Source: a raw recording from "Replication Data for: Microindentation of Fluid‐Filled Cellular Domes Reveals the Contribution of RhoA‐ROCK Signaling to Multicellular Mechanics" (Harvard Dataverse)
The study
Cultured cell monolayers form fluid-filled domes, places where the layer lifts off the dish. The authors indent domes with a micro-tensiometer to probe how RhoA-ROCK signalling relates to multicellular mechanics. Cell type and species are not stated; a lab sheet suggests iPSC-derived choroid-plexus-like epithelium (inferred).

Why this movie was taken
It belongs to a permeability assay with 4 kDa dextran, in which nine fields were each recorded twice at '0hr' and twice at '2hr' of Rho activation, without an untreated time-matched control. This is field 8, first of four recordings, the baseline before Rho activation. Live monolayer, top view, single confocal plane, 4x/0.2 NA. Grey is 488 nm-excited fluorescence, inferred to be the dextran; darker areas then have less dye in the optical section. Cells are not labelled, domes are not annotated, and bright specks are unidentified. Eight frames, 78 s apart, 0 to 546 s by file timestamps; 3.04 µm/pixel, field 3.1 mm wide. No stimulus is recorded during the movie; when dextran was added is not recorded. Contrast is fixed within the movie, with the brightest specks clipped, and cannot be compared between movies. One plane cannot show height.

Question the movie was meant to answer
Before Rho activation, how is the dextran signal distributed across the field, and does it change over about 9 min?

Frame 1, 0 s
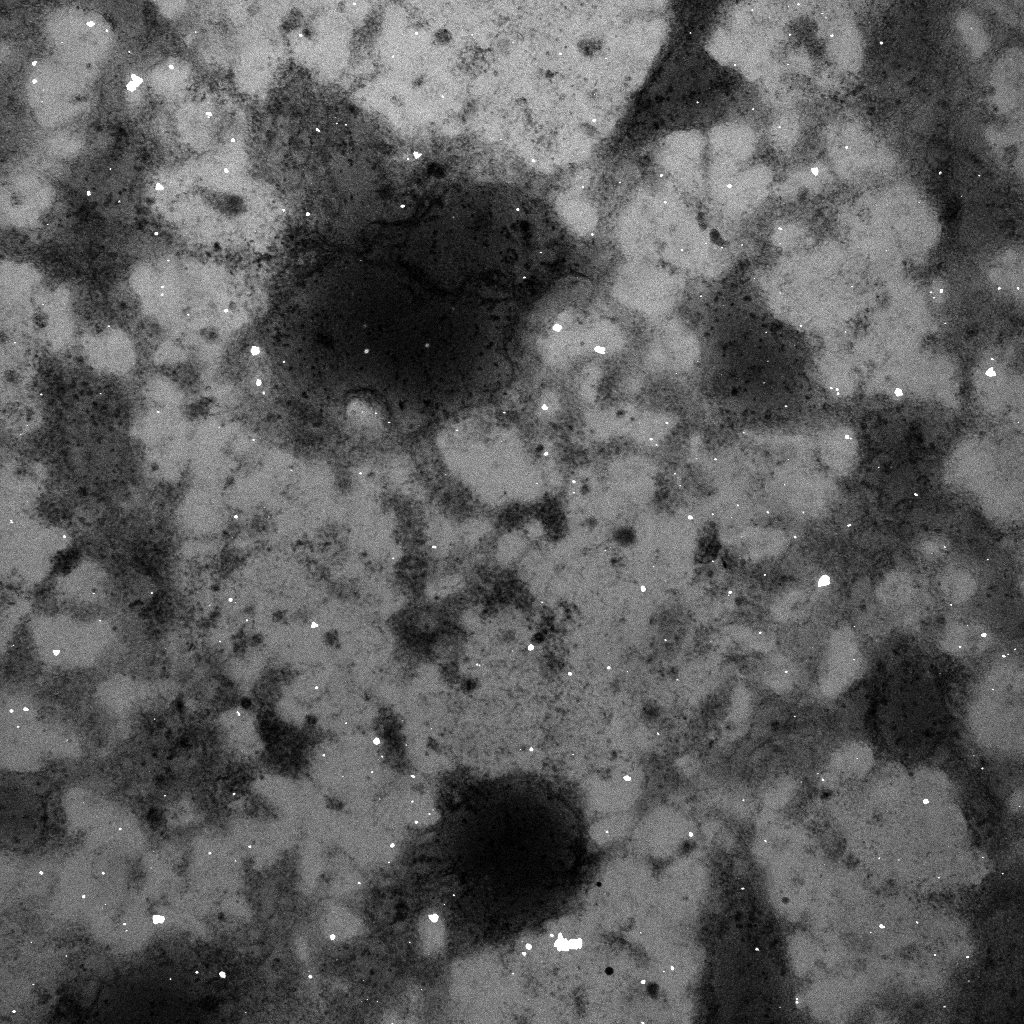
The system is a living epithelial monolayer, probably choroid-plexus-like, bathed in 4 kDa dextran. In absorptive epithelia that form domes, cells pump ions toward their basal side and water follows. Tight junctions limit back-leak, so the trapped fluid lifts the sheet off the dish. Native choroid plexus instead secretes through apical Na+ pumps and has rather leaky junctions (PMC5508927), so if the cells are of that type, how fluid would collect beneath them is open. RhoA, through ROCK, drives actomyosin contraction, which can raise tension in the sheet and strain or remodel the junctions. The assay asks whether Rho activation changes dextran passage; this recording is the baseline.

At the start the dye is already unevenly distributed. It is plentiful in broad, scalloped patches and scarce in bands between them. It is most depleted in two rounded regions about 0.5 and 0.9 mm across, and nearly as depleted in a third region cut off by the field edge. The two whole regions darken gradually inward, as expected if a curved, raised sheet keeps dye out of the fluid beneath it, so they are probably domes with a working barrier. Thick cell mounds displacing dye would look similar, and one plane cannot separate the two. Fine dark lines crossing the larger region may be folds or ridges in the sheet. The small dark grains in the dye-rich patches may be cells or cell clusters that exclude dextran. A single frame cannot show whether dye is crossing the layer or has reached a steady distribution.

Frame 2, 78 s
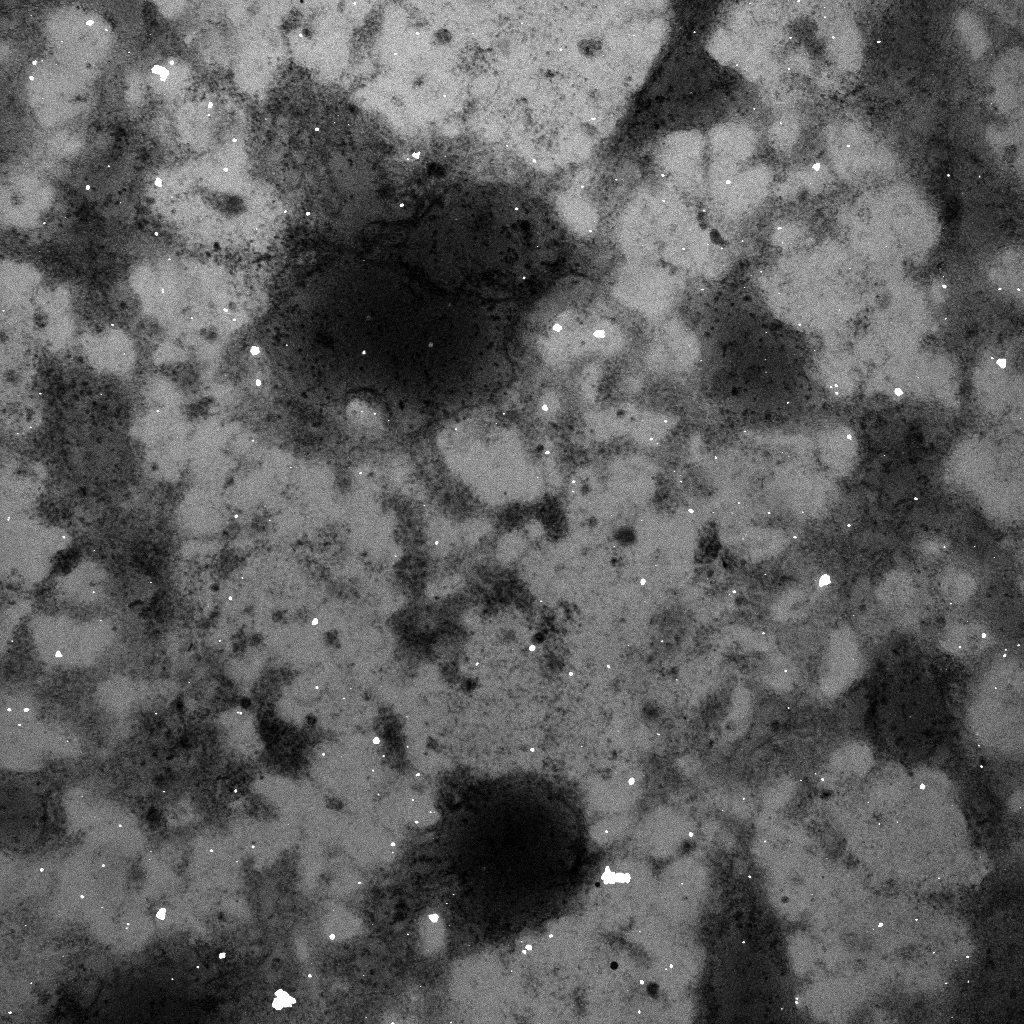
The monolayer holds its dextran distribution almost unchanged over this interval. Both dome-like regions stay depleted, with the same outlines and inward darkening, and the dye-rich patches keep their scalloped edges. Free 4 kDa dextran should diffuse on the order of 150 µm in 78 s, enough to blur such edges in open fluid. Structure therefore probably maintains the pattern: either cells sealed by junctions that slow dye entry, or cell bodies and folds displacing dye from the optical section. Stability alone cannot separate these, and a slow leak could still go undetected.

The fluid over the cells is not still. A bright clump beside the smaller dome travels about 0.25 mm, roughly 3 µm/s, while another bright clump appears near the field edge. That is far faster than epithelial cells crawl, and the surrounding sheet does not move with it, so these are probably loose aggregates or detached cells drifting in the medium. Many smaller specks barely move and are probably attached.

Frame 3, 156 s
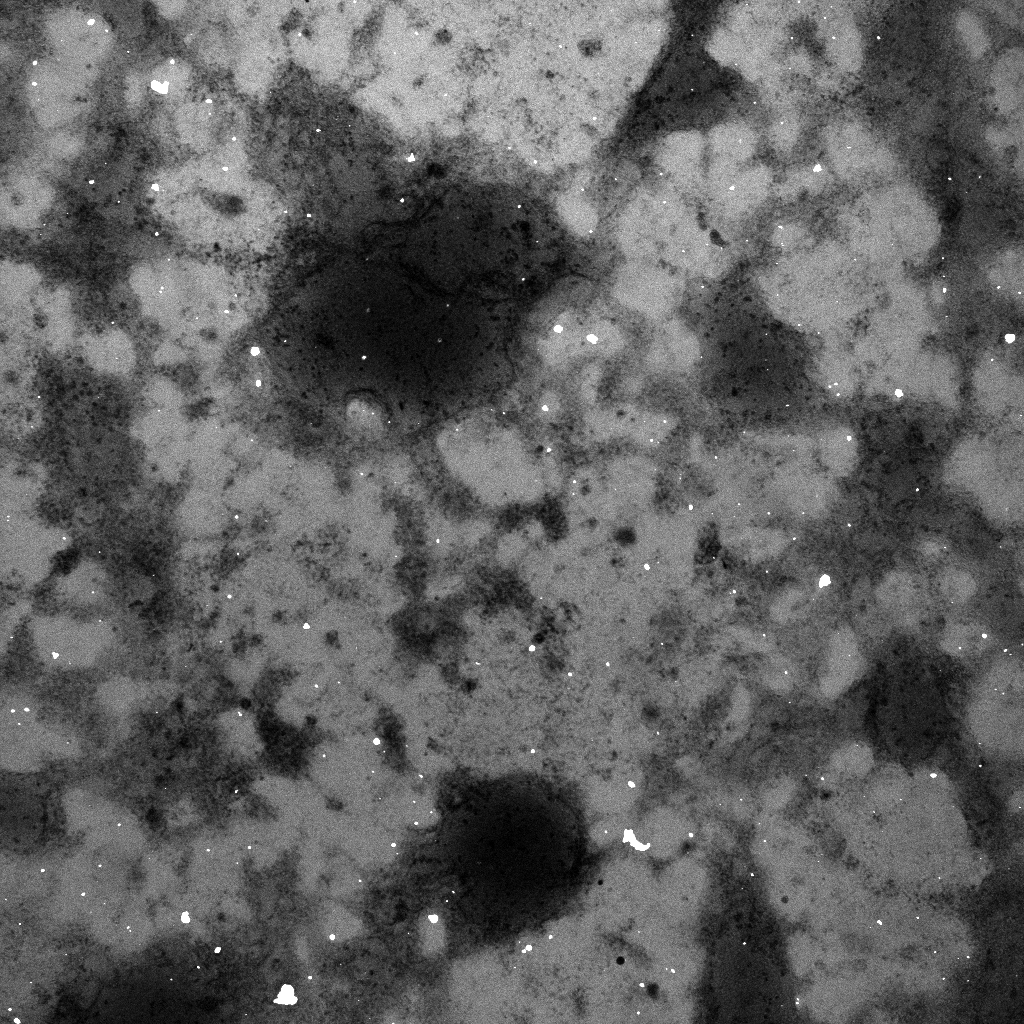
The monolayer still holds its dye distribution: both dome-like regions keep their edges and dark interiors. Signal in the dye-rich patches rises by about 3%, but every part of the field brightens and the dome interiors gain least in absolute terms, so this is not dye filling the domes. Other baseline fields of the same run brighten by about 2% at the matching time, so much of the step is probably instrumental or optical. By 156 s, dye diffusing through open fluid would have covered roughly the smaller dome's radius, yet its interior has not filled. This strengthens the case for a structural restraint, but still does not distinguish a sealed barrier from displacement by tissue.

The medium above keeps moving. The bright clump beside the smaller dome travels about 0.13 mm, roughly half its earlier pace, and goes from compact to curved, as a floppy aggregate would if it turned or bent. Roughly one small speck in six shifts more than 15 µm, in differing directions, while over half barely move, suggesting weak, uneven currents over mostly attached material. A small, round, dye-excluding body near the dome also moves about 25 µm, and another at the dome's margin about 10 µm. Both are too fast for epithelial crawling, so they are probably loose rounded cells or bubbles; neighbouring dark grains stay put.

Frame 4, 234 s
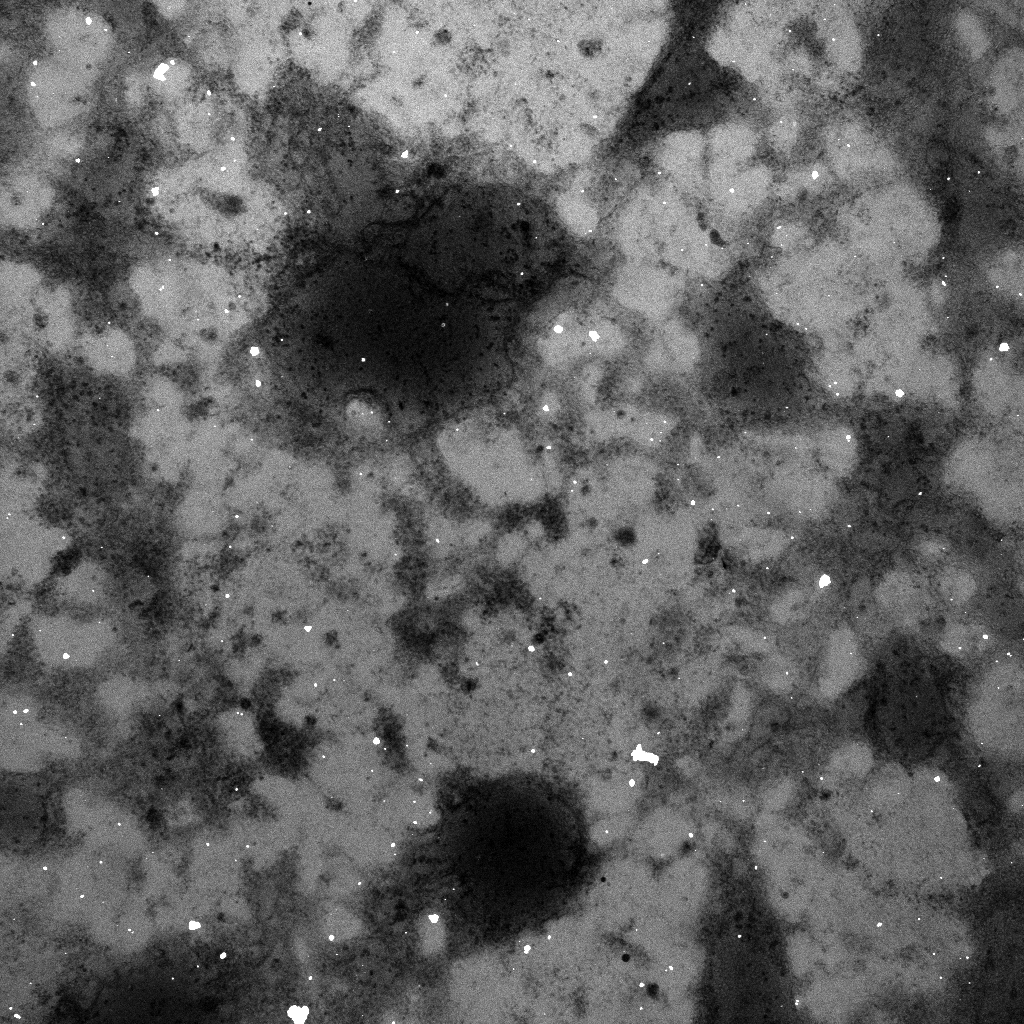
The monolayer keeps its baseline dextran pattern for another 78 s: both dome-like regions retain their outlines and dark interiors, with no visible dye entry or collapse. The medium, meanwhile, is being stirred. The large aggregate moves about 0.25 mm, on past the smaller dome, back to roughly 3 µm/s, and its curved outline becomes a blunt bar. Flow this fast should distort patches of merely unmixed dye, so the fixed edges argue that the depleted regions are held by tissue, although whether by a sealed barrier or by displaced volume remains open.

The currents are uneven. Another aggregate near the field edge shifts about 65 µm in roughly the opposite direction, while a few bright clumps stay in place and are probably attached. At least three round, dye-excluding bodies move about 12–19 µm in similar directions, probably rounded cells or bubbles carried in slower fluid. Within the larger dome's outline, one bright speck shifts about 50 µm, so fluid is probably moving there too, either above or beneath the sheet.

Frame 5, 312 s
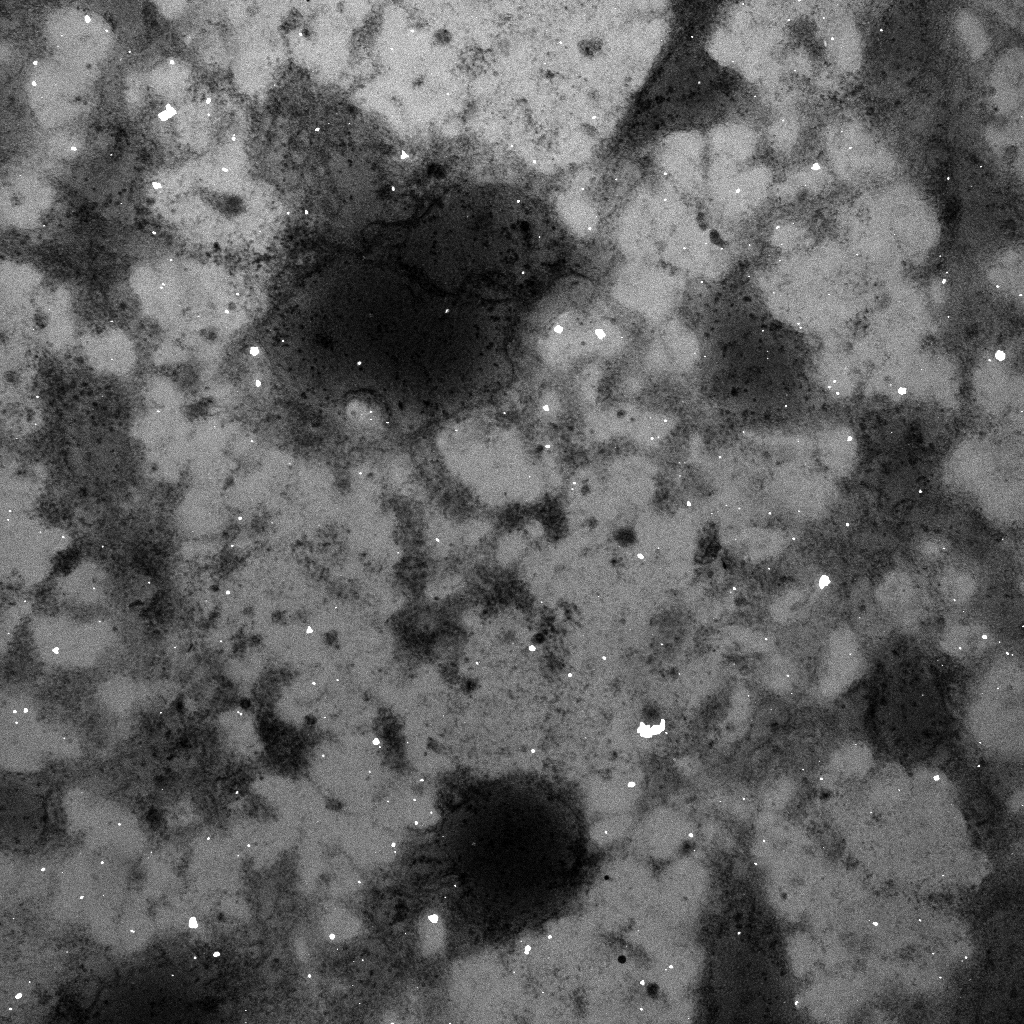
The monolayer still maintains its dextran pattern, now for just over five minutes: both dome-like regions keep their outlines and dark interiors, and nearby dye-rich patches show no visible gain or loss. Any leak is too slow to see here.

The medium keeps circulating, but unevenly. The large aggregate slows to about 80 µm per interval, roughly 1 µm/s, and bends again as it arrives beside a dark cell cluster, which does not shift. Across the field, another clump moves about 125 µm roughly the opposite way, and a third near the edge disappears, probably carried out of view. Two round dye-excluding bodies move only 10–15 µm, in roughly opposite directions, so the shared drift I described at 234 s did not persist.

Within the larger dome's outline, one small speck shifts about 40 µm. Some fluid is therefore probably present in that section, but it could lie above or beneath the sheet, so this does not prove a fluid-filled dome.

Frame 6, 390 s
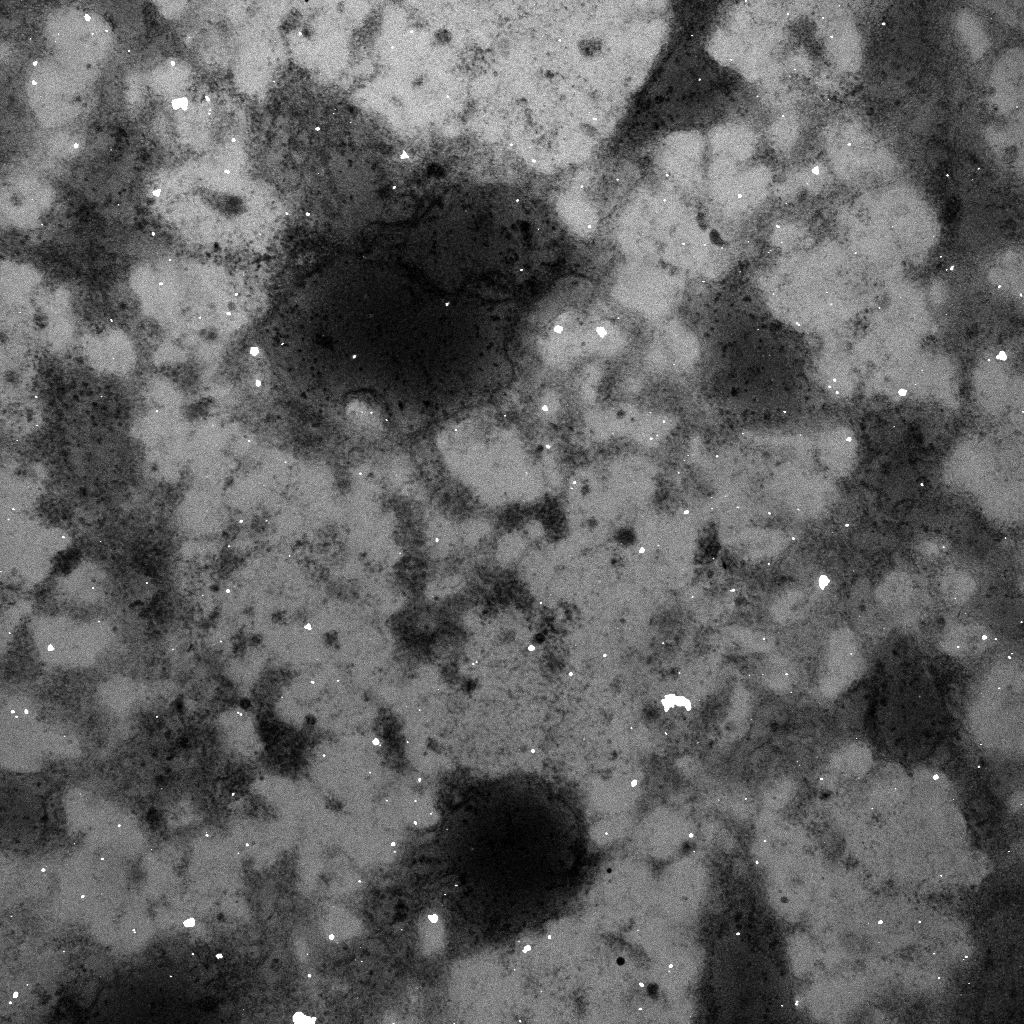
The monolayer still holds its dextran pattern at 6.5 min: both dome-like regions stay dye-poor with unchanged outlines and inward darkening, and neighbouring patches neither gain nor lose visible signal. Without any recorded stimulus, this fits a stable baseline, though it still cannot tell a sealed epithelium from tissue displacing the dye.

The medium keeps carrying loose material. The large aggregate travels about 110 µm (roughly 1.4 µm/s), passing the dark cell cluster and changing from a cup to an arch, probably by turning. The cluster stays put, so it is probably attached and did not snag the aggregate. A smaller clump across the field drifts about 50 µm in a broadly similar direction, and another clump enters at the field edge. Of two round dye-excluding bodies near the smaller dome, one moves about 20 µm and the other less than 10 µm, as local flow would predict.

Two specks within the larger dome's outline shift about 20 and 30 µm, again suggesting fluid there, above or below the sheet.

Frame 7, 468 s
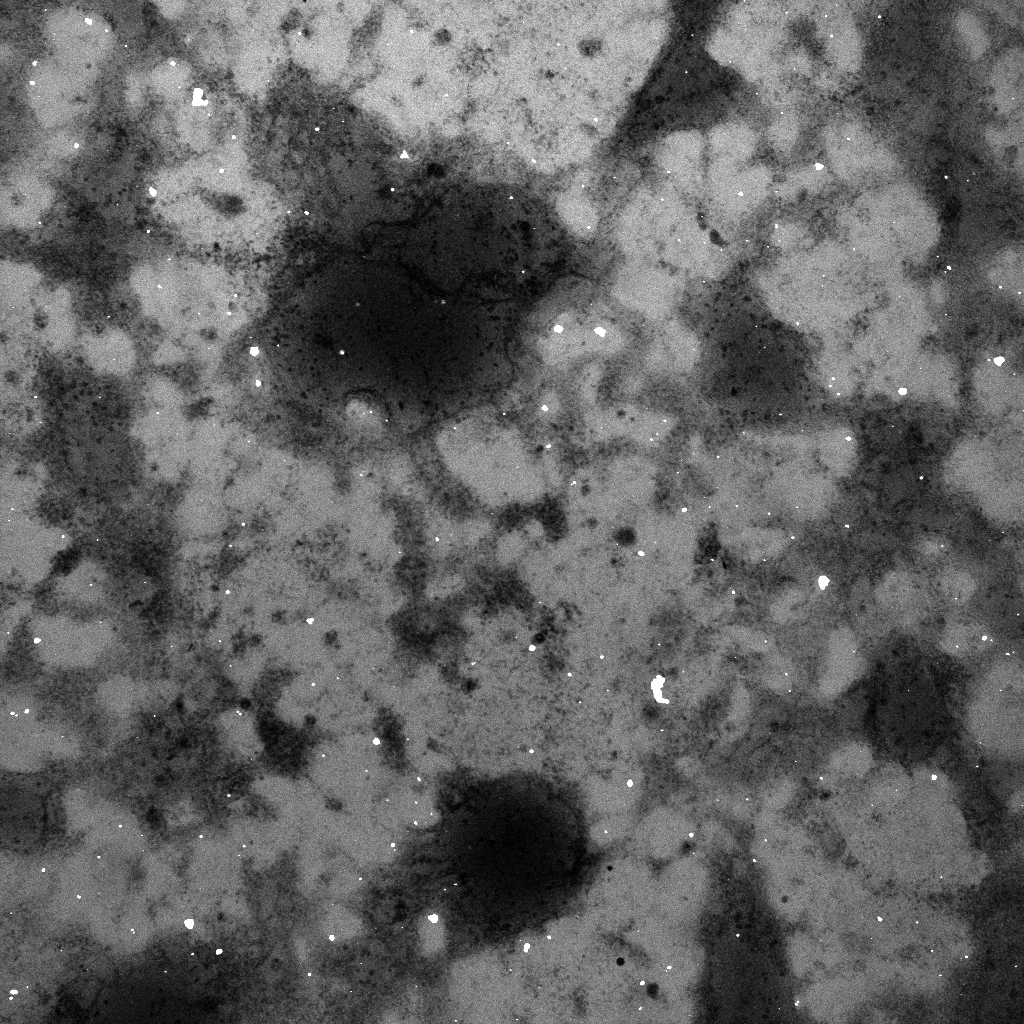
The monolayer keeps its baseline dextran distribution at 7.8 min: both dome-like regions remain depleted, with the same edges and inward darkening, and the neighbouring dye-rich patches hold their signal. The fold-like lines across the larger region also stay in register, so the sheet shows no visible collapse, tearing or large-scale contraction, though a small change in height could be missed.

The medium moves more gently here. The large aggregate drifts about 65 µm (just under 1 µm/s) and swings from lying crosswise to upright, supporting the idea that it tumbles, while the attached cell cluster beside it stays put. A clump across the field moves about 60 µm with an opposite sideways component, and the one that entered at the edge has gone. The two round dye-excluding bodies near the smaller dome scarcely move.

Within the larger dome's outline, one speck shifts about 40 µm while another dims, perhaps leaving the focal plane; whether that fluid lies above or below the cells is still unresolved.

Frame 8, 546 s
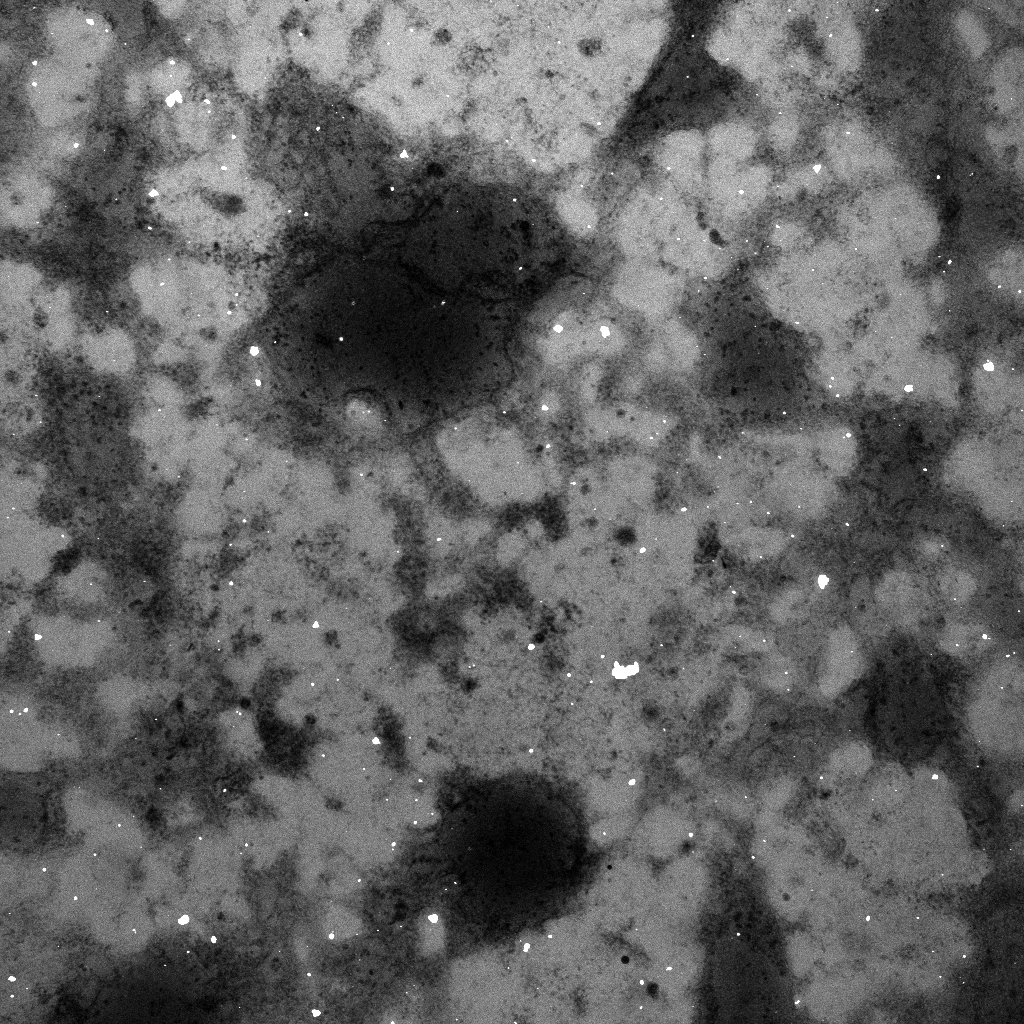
The monolayer ends its 9.1 min baseline with essentially the dextran pattern it began with: both dome-like regions stay depleted and darker inward, with the same outlines. Since the start, signal in the dye-rich patches has crept up by about 4–5%. The rise covers the whole field and is smallest in absolute terms inside the two domes, so it does not look like dye passing into them; slow drift in the optics or mixing of the medium is more likely. The tissue therefore holds a near-steady pattern at this resolution, with no visible collapse or gross leak before Rho activation. Sealed junctions over trapped fluid would explain this, but so would thick cell mounds displacing dye, and slow passage of 4 kDa dextran could still go undetected.

The medium speeds up locally again. The large aggregate drifts about 120 µm (roughly 1.5 µm/s) and swings from upright to crosswise, while the dark cell cluster it leaves behind stays in place. A clump across the field moves about 75 µm, another appears near the field edge, and one round dye-excluding body shifts only about 15 µm, consistent with uneven, probably convective flow. Within the larger dome's outline, one speck shifts about 40 µm while another stays put, so the fluid's level relative to the sheet remains unresolved.

